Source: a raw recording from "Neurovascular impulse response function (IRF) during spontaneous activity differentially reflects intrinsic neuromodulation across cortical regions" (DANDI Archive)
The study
The authors image the dorsal cortex of awake, head-fixed mice through a wide-field microscope during spontaneous activity, with pupil, whisking and body movement recorded, to study how neuronal activity relates to blood supply under different neuromodulation and arousal.

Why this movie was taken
It is one of many resting recordings, not chosen for its content; it may be uneventful. Male Thy1-jRGECO1a mouse, about 124 days old, no stimulus. One hemisphere, front up, midline at right. Four simultaneous panels of the same field, brighter meaning more, left to right: neuronal calcium (jRGECO1a dF/F, -11.1 to +9.2%); acetylcholine (GRAB-ACh dF/F, -28.6 to +31.8%); total hemoglobin change (blood volume, -1.1 to +1.5 uM); deoxyhemoglobin change (-3.0 to +2.5 uM). Single cells are not resolved. Excerpt of 37.4 s, two 10 Hz frames averaged per frame (about 0.2 s), lightly smoothed, masked outside brain; motion and bleaching not corrected by the clip makers. Vessel outlines or dimming in panels 1-2 can be artefacts; ruler-straight lines are not tissue. No spatial scale. Whisking was higher at about 0-7.5 and 24-27 s; measured pupil was about 0.25 of eye diameter until 4.5 s and mostly 0.14-0.21 afterwards.

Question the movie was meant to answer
How do calcium, acetylcholine and hemoglobin signals vary over time and across cortex, and how do they relate to each other and to arousal?

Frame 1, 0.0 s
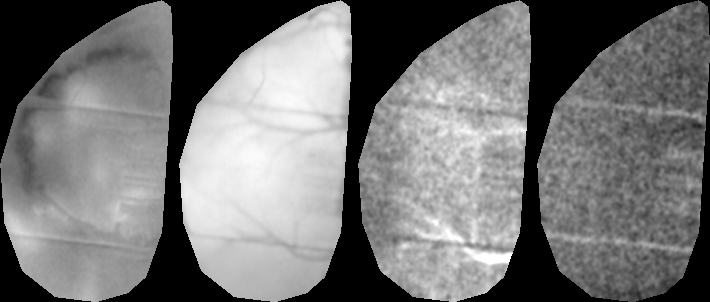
The system is one dorsal cortical hemisphere in an awake mouse, where neurons, basal forebrain cholinergic axons and blood vessels influence one another. Thy1-driven jRGECO1a reports pooled calcium, mostly from excitatory neurons and their processes, while GRAB-ACh reports extracellular acetylcholine. From other work, cholinergic axons become more active during whisking and pupil dilation (PMC10238096), shifting cortex toward a desynchronised state. Active neurons, astrocytes and neuromodulators also adjust arteriolar tone, usually over about a second or more. Dilation raises total hemoglobin, and inflow that outpaces oxygen use washes out deoxyhemoglobin. The recording asks how tightly these signals follow arousal without a stimulus.

The cortex begins in an aroused, high-acetylcholine state: GRAB-ACh is near the top of its range almost everywhere, somewhat less at the posterior end, while the animal whisks with a relatively wide pupil. Unremoved bleaching could inflate this starting level. Calcium is intermediate and uneven, lowest in a frontal-to-lateral arc, with no hemisphere-wide burst. Total hemoglobin is raised in central cortex and most strongly along branching posterior vessels, which do not stand out in deoxyhemoglobin. These could be dilated pial arteries or veins flushed with fresh blood; one frame cannot tell them apart. Deoxyhemoglobin is generally low, consistent with well-oxygenated tissue, though one frame cannot establish what drove it.

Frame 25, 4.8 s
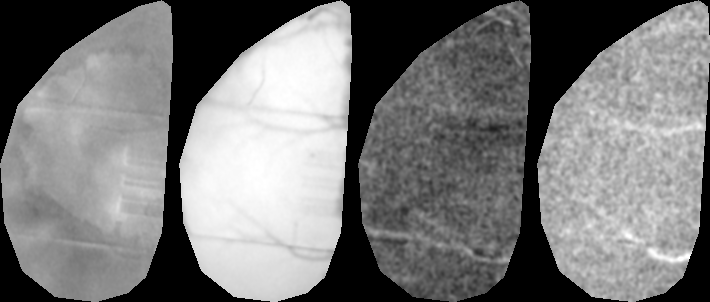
The cortical vasculature swings from a filled, well-oxygenated state to an emptier one while the animal stays aroused. Total hemoglobin peaks near 0.4 s, falls below baseline by 1.6 s and stays low until about 4 s, with a slight recovery by 4.8 s. Deoxyhemoglobin climbs most between 1.6 and 2.4 s and stays high. Less volume with more deoxyhemoglobin suggests that inflow dropped relative to oxygen use, probably as arterioles narrowed. Calcium dips across the hemisphere by about 2% between 0 and 0.4 s and recovers by 2.0 s, so reduced firing may have contributed, but the volume stays low long after calcium recovers. GRAB-ACh dips slightly near 1.4 s, then climbs to 4.8 s, so acetylcholine alone does not set blood volume here. In other work, raised cortical noradrenaline is associated with narrower vessels (PMC11209646), a plausible but unmeasured cause.

Calcium in the lateral arc recovers from its initial low, and by 4.8 s central cortex is modestly more active than posterior cortex. The posterior vessel now stands out in deoxyhemoglobin and its volume signal fades later than that of nearby tissue. It is therefore probably a draining vein, because arterial blood normally stays nearly saturated.

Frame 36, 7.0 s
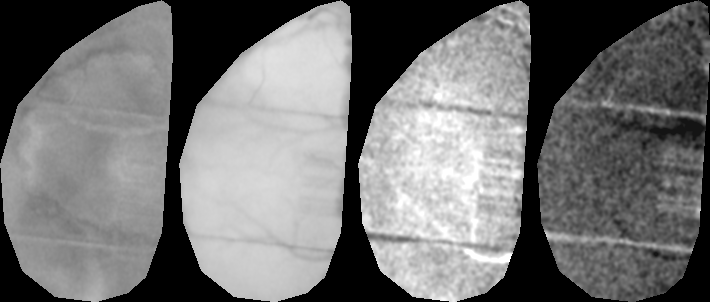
The cortex activates broadly, reaches its acetylcholine peak and then leaves that state while its vessels refill. GRAB-ACh climbs to its highest level near 5.4 s, when the measured pupil has already narrowed, and falls across the hemisphere from about 6.0 s, while whisking is still elevated. Cholinergic release has probably slackened, although hemoglobin absorption may contribute.

Calcium rises everywhere by about 3% between 4.6 and 5.6 s, then declines until 7.0 s. On top of this, neurons fire in local bouts: an anterolateral focus at 5.2 s, then posterolateral patches and a spot at the posterior edge at 5.6 s, with a last posterolateral bout near 6.4 s. These are probably whisking-related sensorimotor areas.

Total hemoglobin steps up by 5.0 s, too early to be explained by the local bouts. Its main climb, however, peaks near 6.8 s, about 1.2 s after the broad calcium peak, as neurovascular coupling would predict. The anterolateral focus gains blood volume roughly a second after its bout, but the strongest filling is central and along branching vessels. Deoxyhemoglobin falls in two steps, so inflow now outpaces oxygen use; firing-driven dilation and easing constriction could both contribute.

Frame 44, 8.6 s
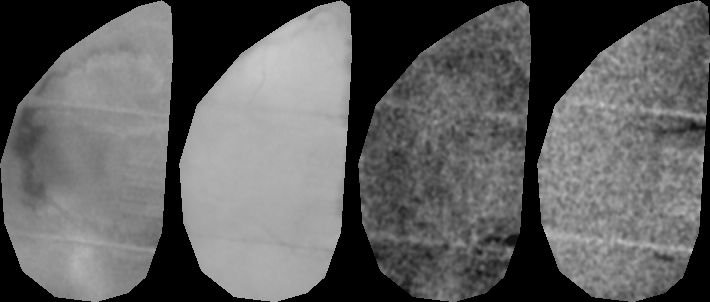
The cortex is leaving the aroused state, and its vessels empty again. GRAB-ACh keeps sliding across the whole hemisphere as whisking ends, even though the measured pupil re-widens to about its usual size. Absorption probably does not explain this slide, because it continues while total hemoglobin falls, so declining acetylcholine release is the better reading.

Neurons fire briefly in anterior patches at 7.2 s. From 7.4 s the frontal arc and lateral cortex turn quiet; the arc recovers by 8.2-8.4 s but lateral cortex stays low, perhaps because whisker-related drive has dropped or because the cortical state is changing. Small posterolateral and posterior foci at 8.4 s show that activity continues elsewhere.

Total hemoglobin stays high through 7.6 s, then drops everywhere within about a second. This follows the hemisphere-wide calcium decline of 5.8-7.4 s, so withdrawal of firing can explain its timing, though perhaps not its full size. Deoxyhemoglobin rises only after 8.0 s, as expected if inflow falls first and oxygen use then catches up. The curved posteromedial vessel dips further than tissue in deoxyhemoglobin and then rises with it, again suggesting a vein. With volume peaks about 6.4 s apart, slow vasomotion may add to the swing, so noradrenaline need not be its sole cause.

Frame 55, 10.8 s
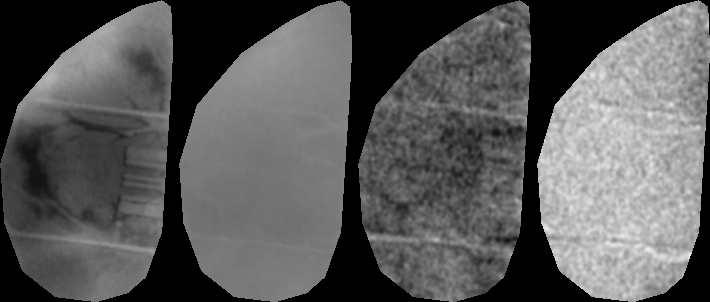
As acetylcholine keeps falling, cortical neurons shift from steady, patchy firing to alternating silence and rebound, and their frame-to-frame calcium swings grow about fourfold. GRAB-ACh declines smoothly across the hemisphere. Calcium dips widely, most in lateral cortex, at 9.4, 10.0 and 10.8 s and recovers at 9.6 and, more strongly, 10.4 s. An anterior arc joins the first two lows. By 10.8 s anterolateral cortex is active beside a silent frontomedial patch, so regions do not all switch together. The spacing of about 0.6-0.8 s suggests slow, delta-range up and down states, known from other work to emerge as cholinergic drive weakens. The lateral quieting just before may have been the start of this, although it was longer and shallower.

Blood volume stays low, recovers slightly near 9.6-10.0 s, most in posterior cortex, then slips again centrally. It does not follow each burst, as slower vessels would not. Deoxyhemoglobin peaks near 9.6 s, then eases, perhaps because the brief refill flushed it or because oxygen use fell. The posteromedial vessel again carries more deoxyhemoglobin than the tissue around it, as expected of a draining vein.

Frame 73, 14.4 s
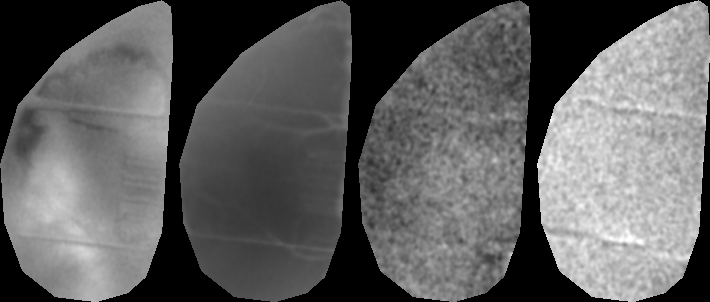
As acetylcholine keeps falling, cortical neurons swing more strongly between silence and synchronous firing. GRAB-ACh drops furthest in central and posterolateral cortex and least frontolaterally, partly because the centre started highest, though refilling blood may exaggerate the dip there. Lateral cortex bursts strongly at 11.2 s, fires a smaller anterior-lateral focus at 12.0 s, falls deeply silent at 12.4-13.0 s and bursts again at 13.2 s. By 13.8 s activity occupies separate posterolateral and medial patches, and by 14.4 s it extends posteriorly and appears frontomedially while anterolateral cortex is quiet. These larger rebounds support the up/down-state reading, but regions still take turns.

Blood volume bottoms near 11.4 s, then recovers from posterior cortex at 12.0 s into central cortex by 12.6 s, lagging frontomedially. The repeatedly bursting lateral focus gains little, perhaps because each burst is brief and followed by silence, so isolated bursts do not explain the refill. Deoxyhemoglobin peaks near 12.8 s, then eases, probably because renewed inflow overtakes oxygen use; slow vasomotion remains plausible.

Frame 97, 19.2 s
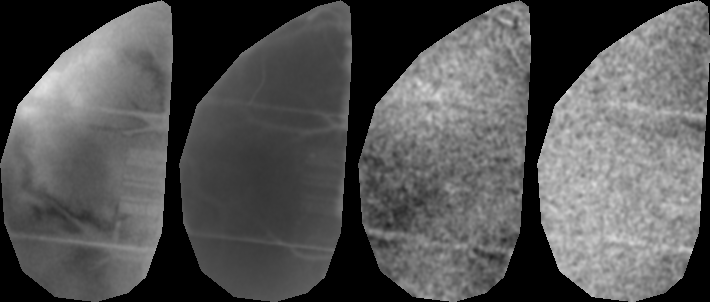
Cholinergic axons probably release a sudden pulse of acetylcholine, interrupting the long decline. GRAB-ACh bottoms near 16.8 s, jumps by about 8% between 17.0 and 17.6 s, then sinks slowly again to 19.2 s. The jump is largest in posterolateral cortex (about 12%) and smallest frontolaterally (about 3%). Total hemoglobin hardly changes during it, so absorption is unlikely to explain it. Whisking and pupil show no matching rise, so any arousal was too slight or too brief for those averages.

Before the pulse, neurons keep alternating between firing and silence. Lateral cortex bursts at 14.8 and 15.4 s, posterior cortex at 15.0 s and a frontal arc at 15.2 s; by 16.0 s the arc and lateral cortex are deeply silent while posteromedial cortex stays active. As acetylcholine jumps, frontal, medial and lateral neurons fire again at 17.4-17.8 s. Calcium swings then become smaller, as expected if acetylcholine stabilises firing, and activity favours anterolateral cortex to 19.2 s.

Posteromedial blood volume peaks near 17.2-17.4 s, about a second after firing there at 15.6-16.4 s. By 19.2 s vessels are fuller frontolaterally and emptier posterolaterally, matching recent firing and quiet. This delay fits neurovascular coupling. Deoxyhemoglobin eases, so inflow probably outpaces oxygen use.

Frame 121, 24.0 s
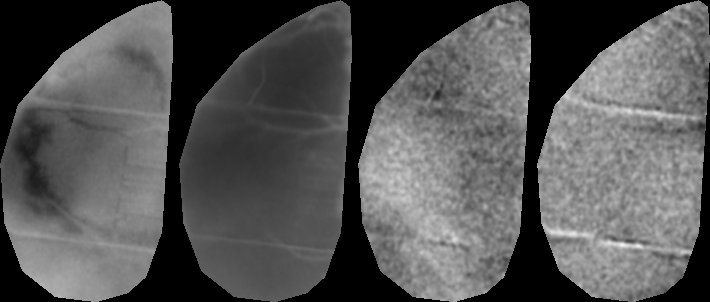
Cortical neurons pass firing from one region to another, and the vessels follow the same route one to two seconds later. Frontal and anterolateral cortex fire until 19.4 s, lateral cortex bursts intensely at 19.8 s, and by 20.4-20.6 s firing has spread through lateral, posterolateral and posterior cortex. Blood volume peaks frontally near 20.4 s, laterally and posterolaterally near 21.4 s, and posteriorly near 22.4 s. This matched sequence strengthens neurovascular coupling over uniform vasomotion. A frontal-to-lateral arc then falls deeply silent at 21.2-21.8 s, rebounds abruptly together at 22.0 s, and after a lateral burst at 22.8 s is silent again at 23.0-23.6 s, as expected of down states separated by brief up states. Deoxyhemoglobin falls from 21.0 s to about 22.6 s, consistent with inflow outpacing oxygen use.

GRAB-ACh sinks to its lowest level so far by 23.2 s, then jumps by about 8% before 24.0 s, strongly in posterolateral cortex (about 13%) and barely in frontolateral cortex. Total hemoglobin changes little, so this is probably a second, regionally biased release pulse. It begins just before the stronger whisking period, suggesting that cholinergic neurons and whisking are recruited together. Paired vessel edges in deoxyhemoglobin then suggest movement, so I do not read them as oxygenation changes.

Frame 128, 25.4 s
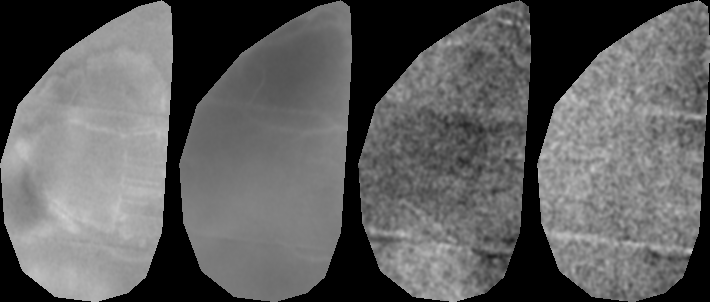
The cortex enters a brief activated state: acetylcholine surges and widespread firing replaces regional silences. GRAB-ACh stays low through 24.8 s, edges up by 25.0 s, then climbs steeply, by about 7% in a single 0.2 s step, reaching its highest level in central-to-posterior cortex. Cholinergic axons have probably stepped up release about a second into the renewed whisking. The measured pupil does not widen, so arousal is supported here by whisking and acetylcholine but not by the pupil. Lost hemoglobin absorption is an unlikely main cause, because posterior cortex brightens while its vessels stay relatively full.

Neurons first continue taking turns: lateral silence at 24.0 s gives way to a frontal remnant by 24.4 s, and anterolateral cortex bursts at 24.8 s beside renewed lateral silence. By 25.2 s central-lateral neurons fire and calcium rises broadly, with only a small lateral patch still quiet at 25.4 s. This fits acetylcholine curtailing the down states.

Total hemoglobin eases from about 24.4 s and is lowest centrally by 25.4 s. The reduced firing of 23.0-24.4 s, about a second earlier, can account for much of this modest loss; arousal-linked constriction, perhaps noradrenergic, may add to it. Deoxyhemoglobin rises only slightly so far.

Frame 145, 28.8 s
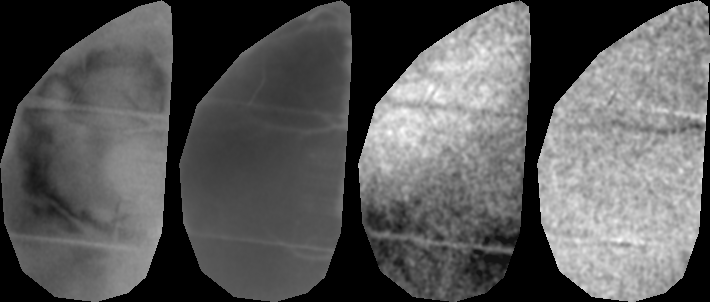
The brief activation collapses: acetylcholine falls, and neurons return to strong regional bursts and silence. GRAB-ACh peaks near 25.8 s at less than its opening level, is clearly declining by 26.6 s and keeps sinking hemisphere-wide. Release has probably fallen, because the signal drops even posteriorly as blood empties there; filling may exaggerate the anterior loss.

Frontal and anterolateral neurons fire increasingly together from 27.0 s, peak near 27.4 s, pause at 28.0 s, resume briefly and fall deeply silent along a frontal-to-lateral arc by 28.8 s. Medial cortex is spared, suggesting another local up-to-down transition.

Vessels refill everywhere by 26.0-26.4 s, about a second after the widespread firing of 25.2-25.6 s, so coupling can explain this filling and the preceding loss was too brief to show sustained constriction. Deoxyhemoglobin bottoms near 26.8 s, consistent with washout, although movement may contribute near the midline and vessels. Blood volume then fills frontally and anterolaterally by 28.8 s, about 1.2 s after their burst, while quieter posterior cortex empties, supporting neurovascular coupling. Deoxyhemoglobin rises broadly even where vessels fill, perhaps because oxygen use outpaces fresh inflow.

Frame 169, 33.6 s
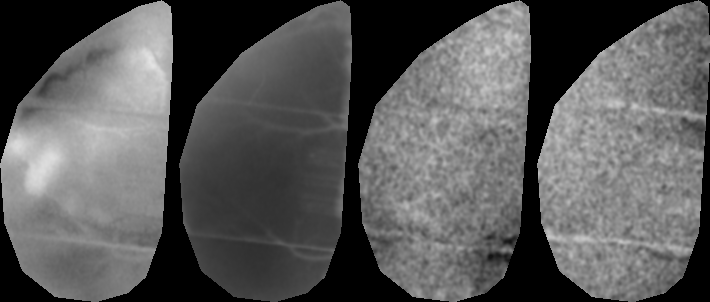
Cortical neurons remain in the low-acetylcholine pattern of local bursts and silences, and blood volume again follows the regions that fired. Frontal cortex bursts at 29.2 s while lateral cortex is still silent, both fire at 29.6 s, and after a widespread low at 30.0 s frontal cortex bursts alone at 30.2 s and again near 31.0 s. Posterolateral neurons stay mostly quiet until 31.6-32.0 s. Frontal vessels fill again by 30.2-30.4 s and stay full through these bursts, while posterolateral vessels, emptiest near 29.6 s, refill between 31.6 and 32.8 s. Lags of about a second in both regions fit neurovascular coupling. Deoxyhemoglobin peaks at 29.6 s, then falls until 32.8 s, most frontomedially, as expected if inflow outpaces oxygen use.

Acetylcholine again rises abruptly: GRAB-ACh sinks until 31.2 s, jumps by about 4% within 0.4 s and then decays. This time frontal cortex gains most (about 6-7%) and posterior cortex least (under 2%), with little change in total hemoglobin, so release is probably biased toward frontal cortex. Calcium lows are shallower afterwards, again consistent with acetylcholine limiting down states. By 33.6 s lateral foci fire intensely beside a silent anterolateral margin, with no matching blood-volume rise yet.

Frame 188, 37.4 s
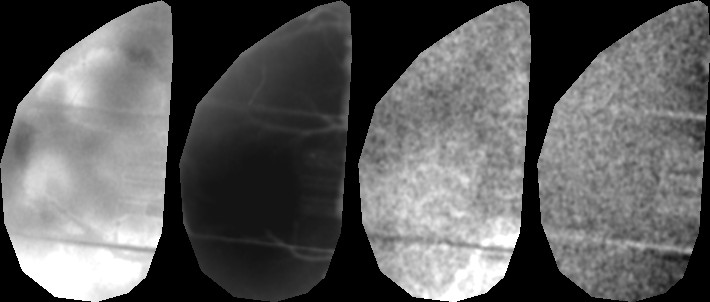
Acetylcholine sinks back to about its previous low of 23.2 s, and cortical neurons make their strongest swings between firing and silence. GRAB-ACh falls steadily, most in central and posterior cortex; posterior cortex goes below its earlier low, whereas frontolateral cortex stays above it, so the fall is uneven. Posterior filling may exaggerate the late dip, but the signal falls centrally without a matching volume rise, so cholinergic release has probably dropped further.

Lateral neurons burst intensely at 34.2 s and are silent by 34.8 s, then rebound at 35.2 s; frontomedial neurons make a similar, weaker switch. Both regions fill with blood by 34.2-35.0 s, within about a second of firing, as neurovascular coupling predicts. Anterolateral vessels empty by 37.4 s, after prolonged local silence.

Posterior neurons fire moderately at 34.6 and 35.4 s, fall silent at 36.0-36.2 s, then fire massively at 36.6-36.8 s and, after a hemisphere-wide silence at 37.0 s, again at 37.4 s. Posterior vessels begin filling at 35.4 s and are nearly full by 36.4 s. The earlier bouts can explain when this filling starts, but it is large for such moderate firing and precedes the massive bursts, so vasomotion or another vasodilator may add to it. Deoxyhemoglobin eases late, most posteriorly, consistent with inflow exceeding oxygen use.

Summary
Cortical neurons, cholinergic axons and vessels form a loosely coupled system: acetylcholine accompanies changes in firing pattern, while firing and slower vascular processes both shape blood supply. Until about 6 s, the whisking animal had high acetylcholine across cortex and modest, patchy calcium. Broad blood-volume swings, peaking near 0.4 and 6.8 s, followed hemisphere-wide calcium changes by about 1.4 s. Acetylcholine then declined, and from about 9 s neurons increasingly alternated between local silence and synchronous rebound, probably up and down states. The decline was broken by abrupt rises near 17.2, 23.6, 25.2 and 31.4 s, each complete within a second and followed by smaller calcium swings. From about 9 s, local blood volume followed local firing by about a second, most clearly as activity passed from frontal to posterior cortex at 19-22 s. Acetylcholine ended near its 23.2 s low, as posterior neurons fired massively. Deoxyhemoglobin often fell during refilling, consistent with washout, but not always.

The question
This movie answers partly. Acetylcholine has a slow, broad component, high at 0-6 s, and fast regional pulses on top. Its link to arousal is incomplete: the 25 s surge comes with whisking, but the measured pupil does not widen then, the 17.2 and 31.4 s pulses lack an obvious whisking or pupil change, and the pupil re-widens after 7.5 s while acetylcholine falls. The pulses argue against bleaching alone, and most occur with little hemoglobin change. Calcium varies faster and regionally, with larger swings at low acetylcholine. Blood volume follows calcium: broadly at 0-9 s (r about 0.85, but only two cycles), and regionally afterwards (r about 0.5-0.7 at lags of 1.0-1.4 s once the hemisphere average is removed). A lag near 1.2 s is known from head-fixed mice, where the correlation is stronger in NREM sleep than in waking rest (PMC7758068); drowsiness is possible here but was not measured. One recording cannot establish causes, and noradrenaline was not measured.

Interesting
1. Acetylcholine pulses differ in place: those at 17.2 and 23.6 s are strongest posterolaterally (about 12-13%, against 2-3% frontolaterally), the 25.2 s surge is broad with a central peak, and the 31.4 s pulse is strongest frontally. Different cholinergic neurons may be recruited; other work finds a dominant cortex-wide cholinergic signal with some axon heterogeneity (PMC10238096). Uneven sensor expression alone would not reverse the pattern. Confidence is moderate. A ligand-insensitive sensor and imaging of cholinergic axons would test it.

2. A frontal-to-lateral arc repeatedly falls silent (16.0, 21.6, 23.6, 28.8, 37.0 s). It may be a sensorimotor network sharing down states. Confidence is moderate, because part of it is already low at 0 s, in high acetylcholine. Atlas registration with laminar recordings could test this, and silencing cholinergic neurons could show whether acetylcholine controls it.

3. Blood volume sometimes changes more than firing predicts. The swings before 9 s are large for modest calcium changes, and posterior vessels fill from 35.4 s after only moderate firing. Vasomotion, noradrenaline or another vasodilator could amplify them. Confidence in any cause is low; arteriole diameter imaging with a noradrenaline sensor would test it.

